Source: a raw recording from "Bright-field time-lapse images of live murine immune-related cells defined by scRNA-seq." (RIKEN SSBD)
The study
The depositors filmed single live mouse cells in bright field, isolated each with an automated cell picker and profiled it by single-cell RNA sequencing, which gave its type. One set covers three cell lines (T cell, leukemia, hematopoietic progenitor); the other covers primary peripheral blood mononuclear cells (CD4+ T, CD8+ T and B cells).

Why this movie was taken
It is one of many in the blood-cell set, pairing live images with sequencing-defined types; nobody chose it for a particular event. It follows one primary B cell, typed after imaging. No treatment, stimulus or control is recorded; medium, temperature and substrate are unknown. Greyscale transmitted light, Nikon Ti2-E inverted microscope, 20x objective, one focal plane, no reporter: brightness is optical contrast and depends on focus. 30 frames, 1 min apart, 0 to 29 min. The field is a 32 x 32 µm crop, enlarged 4x (bicubic) to 400 x 400 pixels (0.08 µm per pixel as shown) with one fixed contrast; no frames dropped or averaged. The crop appears to be re-centred on the cell in each frame (inferred), so travel across the dish cannot be read.

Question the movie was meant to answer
What do this cell's outline, size, shape and internal contrast look like over 29 min, and do they change?

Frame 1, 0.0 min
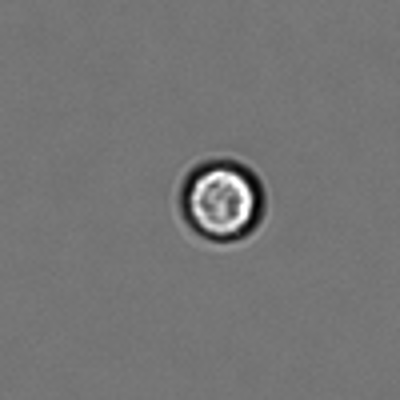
This is a single primary mouse B lymphocyte, typed by its transcriptome only after filming. A resting B cell is mostly nucleus: dense, clumped chromatin fills much of its volume, and a thin shell of cytoplasm holds a few mitochondria and other organelles. Under the membrane, an actomyosin cortex, coupled to the membrane by ezrin-family linkers, sets tension and supports short microvilli. In other work, circulating B cells stay round until chemokine, integrin ligand or antigen drives them to polarise, crawl or spread. With no recorded stimulus, the movie probes the baseline: whether one cell's outline, size and interior hold steady or shift over half an hour.

At the start the cell is round and unpolarised, with no leading edge, uropod or bleb. It spans about 6 to 7 µm to the outside of its dark rim, a size that fits a small, quiescent lymphocyte better than an activated blast. The smooth, complete rim suggests an intact membrane under even cortical tension, and the strong refraction fits a rounded, little-spread cell. The mottled interior probably combines chromatin clumps with overlying organelles, which one unlabelled focal plane cannot separate. A tiny irregularity on the rim could be a small surface projection or attached debris.

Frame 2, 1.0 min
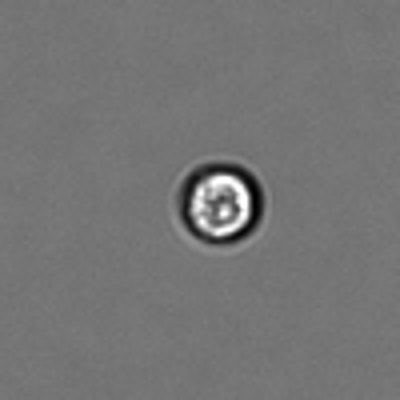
The B cell keeps its volume and rounded shape while the view of its interior changes almost completely. The outer rim still spans the same 6 to 7 µm and stays closed, without bleb or protrusion, so the cortex appears to be holding even tension. Inside, the mottling has a new arrangement: a compact bright spot now sits just off centre beside a dark patch, and the bright inner band has become broader and more broken along one side.

Chromatin clumps in a quiescent nucleus are not expected to rearrange this far in a minute. More likely the loosely attached cell rolled or its nucleus turned, presenting a different face, or organelles in the thin cytoplasm moved across the nucleus. A small focus change could also create the bright spot, so it cannot be named as a vacuole or organelle. The tiny rim irregularity is no longer visible, which fits rolling, retraction or lost debris equally well.

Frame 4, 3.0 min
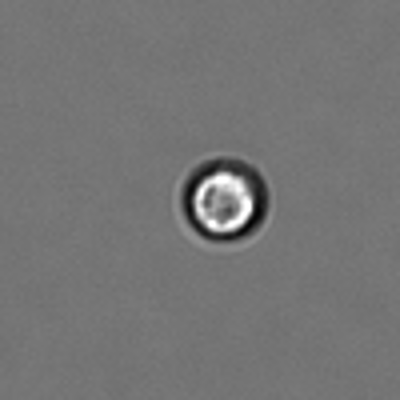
The B cell still holds its size and near-round form, but it has developed a one-sided look that seems to travel around it. By 2 min one sector of the dark rim is broader and weaker, next to a hazy patch in the bright inner band. By 3 min this pairing sits further clockwise, and the two main dark interior patches can be matched to a turn in the same sense. That favours the whole weakly attached cell turning, interior and edge together, over organelles shuffling independently. A uniform focus change would not easily produce a shifting, one-sided pattern. One-minute sampling leaves the direction and the matches tentative.

The softer sector may be where the nucleus lies off centre and the cytoplasm is thicker, probably holding clustered organelles. A shallow cortical bulge moving around the edge would look similar. No distinct bleb, lamellipodium or uropod has formed, so this is not evidence of polarised crawling.

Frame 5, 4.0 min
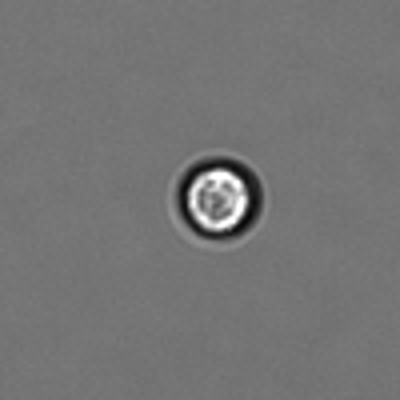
The B cell weakens its one-sided look within a minute and becomes nearly symmetric at about 7 µm, while its slow clockwise turn seems to continue. The hazy gap in the bright inner band has largely closed and the pale sector of the rim has darkened, but a broader, slightly paler stretch remains, and it lies roughly 35° further clockwise than at 3 min. The interior resolves into several smaller dark patches, yet its overall arrangement carries over with a clockwise shift of about 10°.

Edge and contents therefore still move in the same sense, which supports the whole weakly attached cell turning, now more slowly. A turn purely in the viewing plane would not by itself fade the soft sector, so the cell probably also tilted, carrying some of its thicker, probably organelle-rich cytoplasm above or below the nucleus. Relaxation of a shallow cortical bulge would also fit, and a focus shift could contribute. No stable front or rear has formed. A tiny speck at the inner edge of the rim cannot be linked to the first frame's irregularity.

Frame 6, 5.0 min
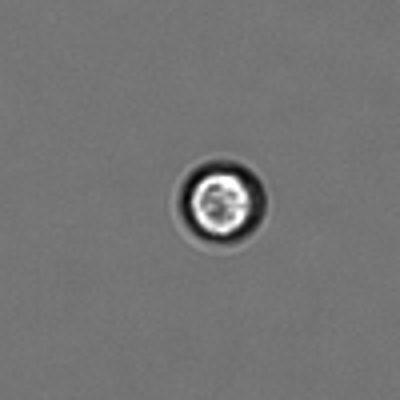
The B cell strengthens its one-sided look again while its diameter stays near 7 µm. Just clockwise of where the slight extra breadth lay at 4 min, the dark rim is now wider, weaker and faintly textured, and the bright inner band beside it is flattened and crossed by a narrow dark line. This suggests that the nucleus sits off centre, leaving a thicker wedge of cytoplasm, probably with organelles, on that side. A shallow cortical bulge would look similar. The line could be a nuclear indentation, a boundary between organelles or a membrane fold; bright field cannot decide.

The interior pattern shifts about 15° clockwise, close to the shift of the thick side, and a similar tiny speck at the inner edge of the rim moves further the same way. A further modest turn of the whole cell, with some tilt, explains these shifts best. The asymmetry has therefore persisted since 2 min, fading at 4 min without disappearing and travelling around the edge. A side that drifts with the cell's contents, without a leading edge or distinct bleb, is built-in unevenness rather than evidence that the cell has polarised.

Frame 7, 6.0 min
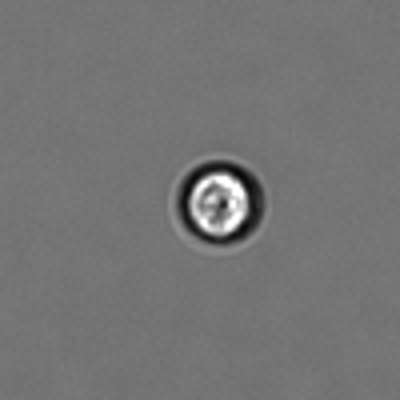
The B cell stops turning and keeps its thicker side in the same place, while only part of its interior changes. The rim there is still broad but now darker and smoother, and the bright inner band beside it has closed into a slightly elongated oval. The narrow line crossing that band is gone, so it was probably a passing organelle boundary or membrane fold, or a view lost as the cell tilted, rather than a lasting nuclear cleft. The broad arrangement of dark mottling still matches the previous minute.

A compact dark spot now sits near the centre beside a bright one. It could be a dense organelle, a chromatin clump or a small indentation, and a slight focus change could sharpen it. It recalls the bright-dark pairing at 1 min, but cannot be traced to it. Because the thick side and the overall mottling stayed put, the new spot points to a small tilt or to organelle movement rather than a large roll. The diameter holds near 7 µm, with no protrusion or bleb.

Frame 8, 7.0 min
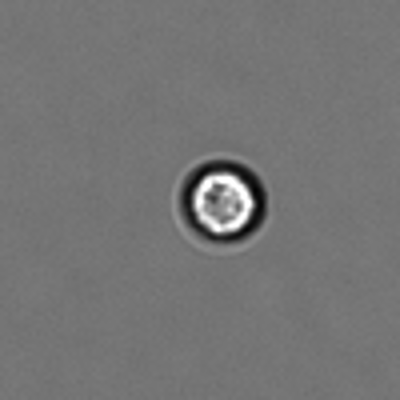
The B cell now loses the one-sided profile it had carried since 2 min, returning to a nearly even, round edge at about 7 µm. The broad rim sector has narrowed to match the rest, so the thicker cytoplasm has probably rolled above or below the nucleus, or a shallow cortical bulge has relaxed. The interior shows no clear match to the previous minute at any in-plane angle, which favours a larger out-of-plane roll. The side's slow travel around the edge before this loss again looks like reorientation of an uneven cell rather than stable polarity.

The compact dark spot near the centre is gone, and two dark patches now lie off centre on the side away from the formerly thick sector, with a smaller one opposite. The spot was therefore probably a view-dependent feature or a mobile organelle, not a fixed landmark. The bright inner band has become slightly angular, with a small point toward the formerly thick side. That could reflect uneven cytoplasm or nuclear contour, but focus also shapes this band. No bleb or protrusion has formed.

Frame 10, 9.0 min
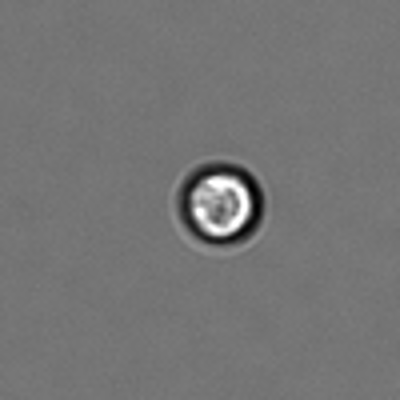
The B cell's interior becomes one-sided again, but this time its outline stays round. By 8 min the bright inner band is notched at one point beside a compact bright spot, and the dark interior patches have broken into a new pattern. By 9 min that notch has closed, and a wider hazy gap with faint streaks has opened in the band, roughly opposite the side that was thick at 5 to 6 min. Most of the dark mottling now lies on the far side of the gap.

Because the rim beside the gap is only slightly weaker and does not bulge, a cortical bulge explains this episode poorly. More likely the cell rolled or its nucleus shifted, bringing organelle-rich cytoplasm into view there. A bright spot at 9 min sits further clockwise than the one at 8 min, but the gap has switched to its other side, so a rigid in-plane turn does not fit. Diameter holds near 7 µm, with no protrusion: the cortex remains steady while the interior view changes.

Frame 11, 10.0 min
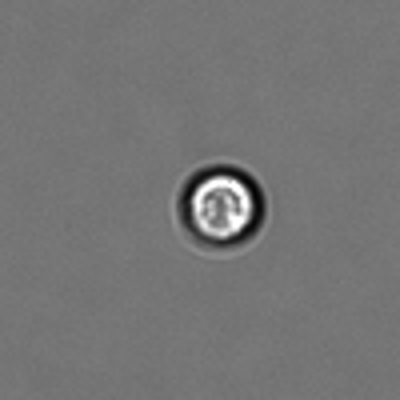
The B cell closes the gap in its inner band within a minute and shows a more evenly arranged interior, while its outline stays round at about 7 µm. The dark patches that crowded one side now form an arch around the centre with a broad dark stem through the middle. One reading is that the nucleus is now seen more face-on, with chromatin clumps near its envelope and centre. Overlying organelles or a small focus change could produce a similar pattern.

A broad bright patch now interrupts the arch, well away from the 9 min bright spot. Matching the two would need a large turn in the viewing plane, and the hazy gap has not reappeared at the matching position, so an out-of-plane roll or organelle movement is likelier. The rim is slightly softer along one lower sector, where the faint outer edge also lies about 0.2 µm further out, but this is too shallow to call a bleb or protrusion. The 9 min gap was therefore short-lived, again without evidence of stable polarity.

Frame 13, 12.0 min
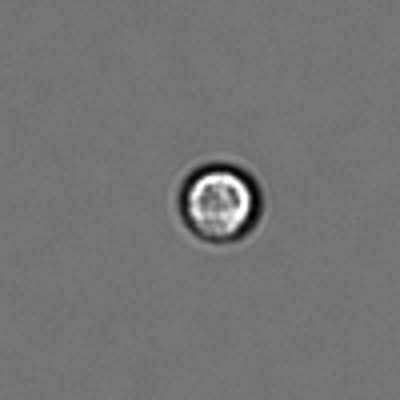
The B cell now shows its clearest sign yet of an off-centre nucleus. At 11 min the bright inner band opens into a streaked, hazy gap on the lower side, where the rim was already slightly soft at 10 min. By 12 min the gap is broader and finely granular, and most of the dark mottling forms a rounded mass on the opposite side, separated from it by a paler strip. The mass is probably the nucleus, and the granular wedge thicker cytoplasm where mitochondria and other organelles gather, as is common beside lymphocyte nuclei.

The arch and stem seen at 10 min are gone, and the compact dark centre at 11 min lasts one frame, so they are poor landmarks. Between 11 and 12 min, however, the interior as a whole matches after a counter-clockwise turn of about 30°, and the gap moves the same way. A modest turn of the whole cell, plus a tilt bringing the wedge further into profile, fits best. This is the reverse of the clockwise turn at 2 to 5 min, so the cell rocks rather than spinning steadily. The rim is thinner at 12 min and the apparent diameter slightly smaller, by 0.1 to 0.2 µm; a focus shift could cause both, so I would not call it shrinkage. The outline stays round, without bleb or protrusion.

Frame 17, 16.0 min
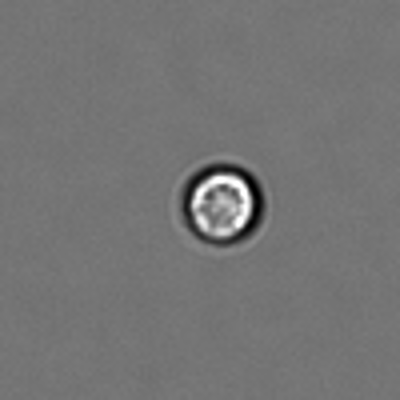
The B cell keeps its thicker side in nearly the same place and holds one view unusually long. By 13 min the hazy gap has narrowed, and a dark stem crosses the pale strip from the main mottled mass toward the former wedge. A dark lobe stays on that side through 15 min. The lower rim remains soft and the inner band beside it dim from 12 to 16 min, while the interior pattern carries over from minute to minute with only a few degrees of turn and is almost unchanged from 14 to 15 min. By 16 min the lobe is gone, leaving dark patches arranged in a ring around a paler centre.

This asymmetry is therefore sustained for several minutes, although it brings no front or rear. The reorientation looks intermittent, as if a weakly held cell were briefly anchored and then released, though organelle movement or a focus shift could contribute to the change at 16 min. The ring may be peripheral chromatin clumps seen face-on, or organelles around the nucleus. Because the stem crosses the strip, my nucleus-and-wedge boundary at 12 min is less secure than I implied.

The width is within edge uncertainty of earlier values. A faint shoulder on the rim at 16 min is too slight to call a protrusion or bleb.

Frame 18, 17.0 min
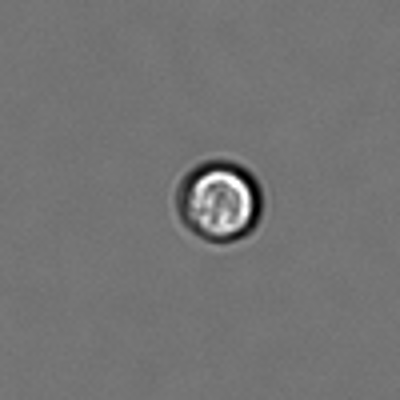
The B cell becomes more one-sided, and this time its outline changes slightly along with its interior. On the side where a faint shoulder sat at 16 min, the dark rim is now broad and weak, and the bright inner band beside it has broken into a granular gap. The width across that side rises by only about 0.2 µm, to about 7.2 µm at the faint outer edge, while the perpendicular width does not change, so general swelling is unlikely. Most of the change is a broader, paler rim rather than outward growth.

A perfect sphere turning would keep its outline, so either a slightly uneven cell rolled its thicker, probably organelle-rich side into profile, or the cortex pushed out a shallow, broad bulge. The 16 min shoulder may have been the start of this, so I was perhaps too quick to set it aside. The dark ring has become an arch with a central stem, which fits a roll better than a bulge alone. There is still no distinct bleb, lamellipodium or uropod.

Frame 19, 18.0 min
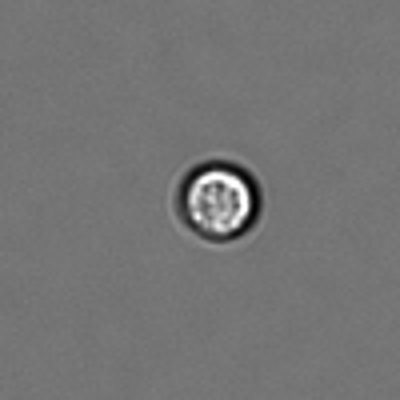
The B cell draws its granular gap closed within a minute, but the outline on that side has not fully recovered. The bright inner band is nearly continuous there again, apart from a compact bright spot and some beading along the lower edge, and the main dark rim is narrower and darker. Outside it, a faint grey shoulder remains, much as at 16 min. The width is about 6.6 µm to the main rim, but about 7.2 µm if the shoulder is included.

The projecting side has therefore probably tilted partly out of focus, or a shallow cortical bulge is settling back; either would leave a weak shoulder. The arch and stem have broken into more separate dark patches, yet the broad interior arrangement carries over with almost no turn. A large roll is therefore unlikely in this minute, and a small tilt or a settling bulge fits better. Because the shoulder has stayed on the same side for three frames, a small, real unevenness in the cell surface now seems likelier than edge noise. It has not sharpened into a bleb or leading edge.

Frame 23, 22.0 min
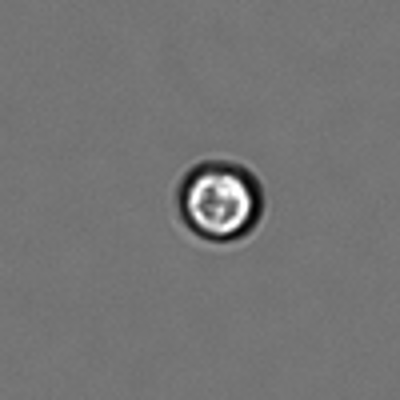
The B cell loses the shoulder on its surface, becomes very slightly oval, and keeps changing its interior view. By 19 min the shoulder has gone and the rim there is narrow and dark, so the projecting side has probably rolled out of profile, or a shallow cortical bulge has settled. The outline at that moment is about 9% longer than wide, roughly 7.2 by 6.6 µm, then nearly round again at 20 min and slightly oval at 22 min. The average diameter stays near 7 µm, showing no net swelling or shrinkage, so these are small shape changes or tilts of an uneven cell.

Inside, a compact bright spot at 20 min gives way to a crescent beside a dark centre at 21 min. By 22 min a broad bright patch lies on the upper side, with the dark mottling crowded away from it. The upper inner band becomes hazy at 21 min, and the rim above it is broader and slightly weaker at 22 min. Thicker cytoplasm may therefore be coming into profile at a new site, after the lower side had stayed soft for much of 10 to 18 min, though organelle movement or a small focus change could contribute. The asymmetry's changing position again argues against stable polarity, and no bleb or leading edge forms.

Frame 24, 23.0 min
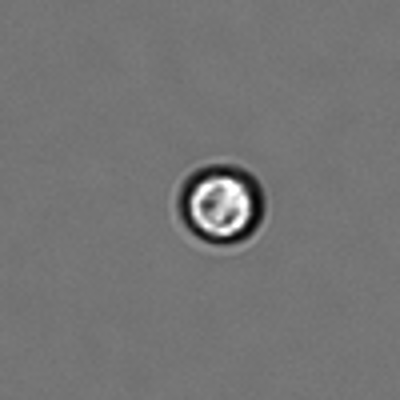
The B cell turns slightly clockwise, carrying its thicker side and interior pattern with it. The rim directly above the cell, broad and slightly weak at 22 min, is narrower and darker, and the softest stretch now lies roughly 40° further clockwise, with the dim stretch of inner band beneath it moved the same way. The interior as a whole matches the previous minute after a clockwise turn of about 15°. The thicker side suggested at 22 min therefore persists and travels rather than vanishing, as expected if a weakly held cell turns as a unit, with some tilt to account for the unequal shifts.

The dark mottling has split into two main patches on opposite sides, roughly where its two lobes lay a minute ago, with a paler strip replacing the bridge between them. They may be chromatin clumps seen from a slightly different angle, or organelles that moved apart over the nucleus; a small focus change could also deepen their contrast. The outline stays slightly oval, about 7.2 by 6.6 µm, without bleb or protrusion, which fits steady volume and cortical tension.

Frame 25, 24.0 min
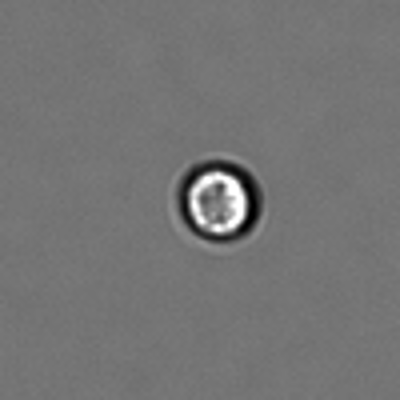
The B cell continues its small clockwise turn, and its thicker side now lies along one flank. There the dark rim stays broad and its outer edge softens into a faint shoulder, while the bright inner band becomes a slightly upright oval but stays closed. This resembles the broad, dark rim and oval band at 6 min, so a thicker or slightly uneven side of the cell is again partly in profile. A shallow cortical bulge remains possible.

The interior pattern matches the previous minute after a further clockwise turn of about 15°, and the broad rim and dim inner band shift the same way, so edge and contents again move together. The turn does not explain everything: the pale strip gives way to a continuous grey mottled mass, the upper patch darkens and the lower one weakens. A slight out-of-plane tilt, organelle movement or a small focus shift could account for that remainder. The split at 23 min was therefore probably a passing view rather than a lasting separation. Diameter stays near 7 µm, without a distinct bleb or leading edge.

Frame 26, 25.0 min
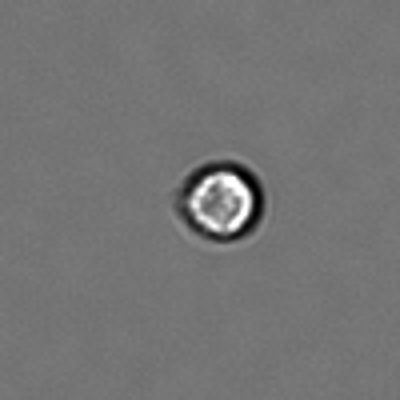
The B cell now shows its first distinct, local surface projection, on the flank opposite the 24 min shoulder. A small blunt point reaches about 0.5 µm beyond the main edge, where the dark rim is weak and grey. The bright inner band has become angular, with one corner facing the point, so the cell's edge or underlying cytoplasm is probably distorted there too. Attached debris alone would explain that corner less well.

The point could be a small bleb, where cytoplasm pushes out membrane over a locally weakened cortex, or an actin-supported ruffle or cluster of microvilli. The interior can be matched to the previous minute by a counter-clockwise turn of roughly 35°, reversing the recent clockwise drift. A turn in the viewing plane alone cannot have delivered the point, because no comparable bump stood anywhere on the edge at 24 min, but an out-of-plane tilt could have brought one into profile. A narrow dark line now crosses the lower inner band, recalling the one at 5 min, and may be a fold or organelle boundary.

Away from the point, the cell remains round and 6.5 to 7 µm wide. One projection in one frame does not establish polarity or crawling.

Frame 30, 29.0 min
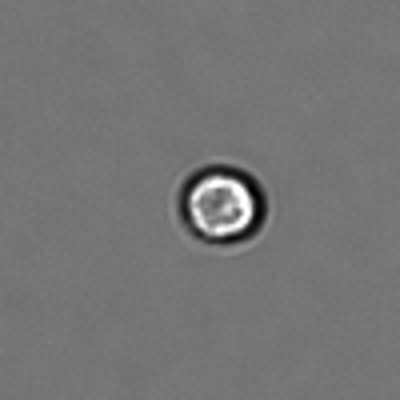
The B cell loses its surface point within a minute and ends the movie slightly elongated but still unpolarised. By 26 min the rim where the point stood is dark and smooth again, while the interior pattern is largely unchanged and has hardly turned. A roll carrying the point out of profile is therefore less likely than the cell withdrawing it. In other cells, blebs expand for 10 to 30 s and retract over 1 to 2 min [PMC4632591], which fits a point seen in one frame only; a small ruffle could also withdraw in that time.

The interior then changes again: two dark patches flank a pale strip at 26 min, rearrange at 27 min, perhaps with a counter-clockwise turn, and give way to a dark crescent along one side at 28 min. At 29 min a compact dark patch lies beside a bright spot, on the flank opposite the former point. The rim there is broader, and the cell measures about 7.4 by 6.6 µm, its most elongated outline so far, so a slightly uneven cell has probably tilted again, though mild cortical deformation is possible.

Over 29 min, the cell shows no sustained growth, spreading or lasting front and rear. Its steady size and intact edge fit a quiescent, loosely held lymphocyte, with the shifting interior most simply explained by intermittent turning and rolling, plus some organelle movement or focus change.

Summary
A resting B cell packs a large, clumped nucleus into a thin shell of cytoplasm, while an actomyosin cortex under tension keeps it round until chemokine, integrin ligand or antigen drives it to polarise or spread. This cell largely held that baseline, staying about 7 µm across with an intact edge from 0 to 29 min; its average diameter varied by only about 0.2 µm.

Its interior view, however, changed in most minutes. A softer, thicker-looking side suggests an off-centre nucleus with more cytoplasm beside it. That side was present from 2 to 6 min while it travelled clockwise around the edge, appeared briefly at 9 min, stayed on the lower side for much of 10 to 18 min, and appeared at the top at 21 to 22 min before travelling clockwise to 24 min. At 2 to 5 and 22 to 24 min the interior turned in the same sense as the edge, and at 11 to 12 min both turned the other way. The cell therefore seems to rock and roll as a loosely held unit, in either direction, with a hold at 12 to 15 min when the view hardly turned. Organelle movement, nuclear turning or focus shifts may contribute. The surface varied less: a faint shoulder at 16 to 18 min, a 0.5 µm point at 25 min, gone by 26 min, and slight elongation at 19, 22 to 23 and 29 min. No lasting front or rear formed.

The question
The movie answers the question partly. Size and outline are clear: the cell is small and nearly round, without sustained growth, spreading or polarity. Its length exceeds its width by about 5% for most of the movie, rising to 9% at 19 min and 12% at 29 min (7.4 by 6.6 µm), while another B cell of the same dataset, with obvious protrusions, reaches nearly 80%. The shoulder at 17 min widens the cell by only about 0.2 µm. Internal contrast clearly changes, from even mottling at 0 min to a narrow line at 5 min, a granular wedge at 12 min and a bright patch at 22 min. What those features are, and whether cell or contents moved in every step, cannot be settled from one unlabelled focal plane at one-minute sampling.

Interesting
First, edge and interior turned together in several steps while the outline stayed steady. Whole-cell turning is likely (moderate confidence). No motor is needed: by calculation, a free sphere of this size in a watery medium would turn thermally by roughly 30 to 50° a minute about any axis, so the hold at 12 to 15 min may mark a brief attachment. An off-centre nucleus turning inside a stationary cortex remains possible. Fast z-stacks with a DNA dye and surface-bound beads would separate the two and control for focus.

Second, a granular wedge lay beside a mottled mass, best seen at 12 min, and its side stayed soft for several minutes. It could be mitochondria and other organelles clustered near the centrosome, which in resting lymphocytes is tethered to the nucleus by centrosomal actin [PMC4802043], a built-in asymmetry without migration. Confidence is low to moderate, because later frames blurred the boundary. Mitochondrial, centrosomal and nuclear labels in 3D would test it.

Third, the blunt point at 25 min appeared beside an angular inner band and was gone by 26 min while the interior hardly turned. That favours withdrawal of a small bleb or ruffle over a bump rolling out of view (low to moderate confidence, one frame). Imaging membrane and F-actin every few seconds would help: a new bleb initially lacks cortical actin, whereas a ruffle contains it. Myosin inhibition should reduce blebs.

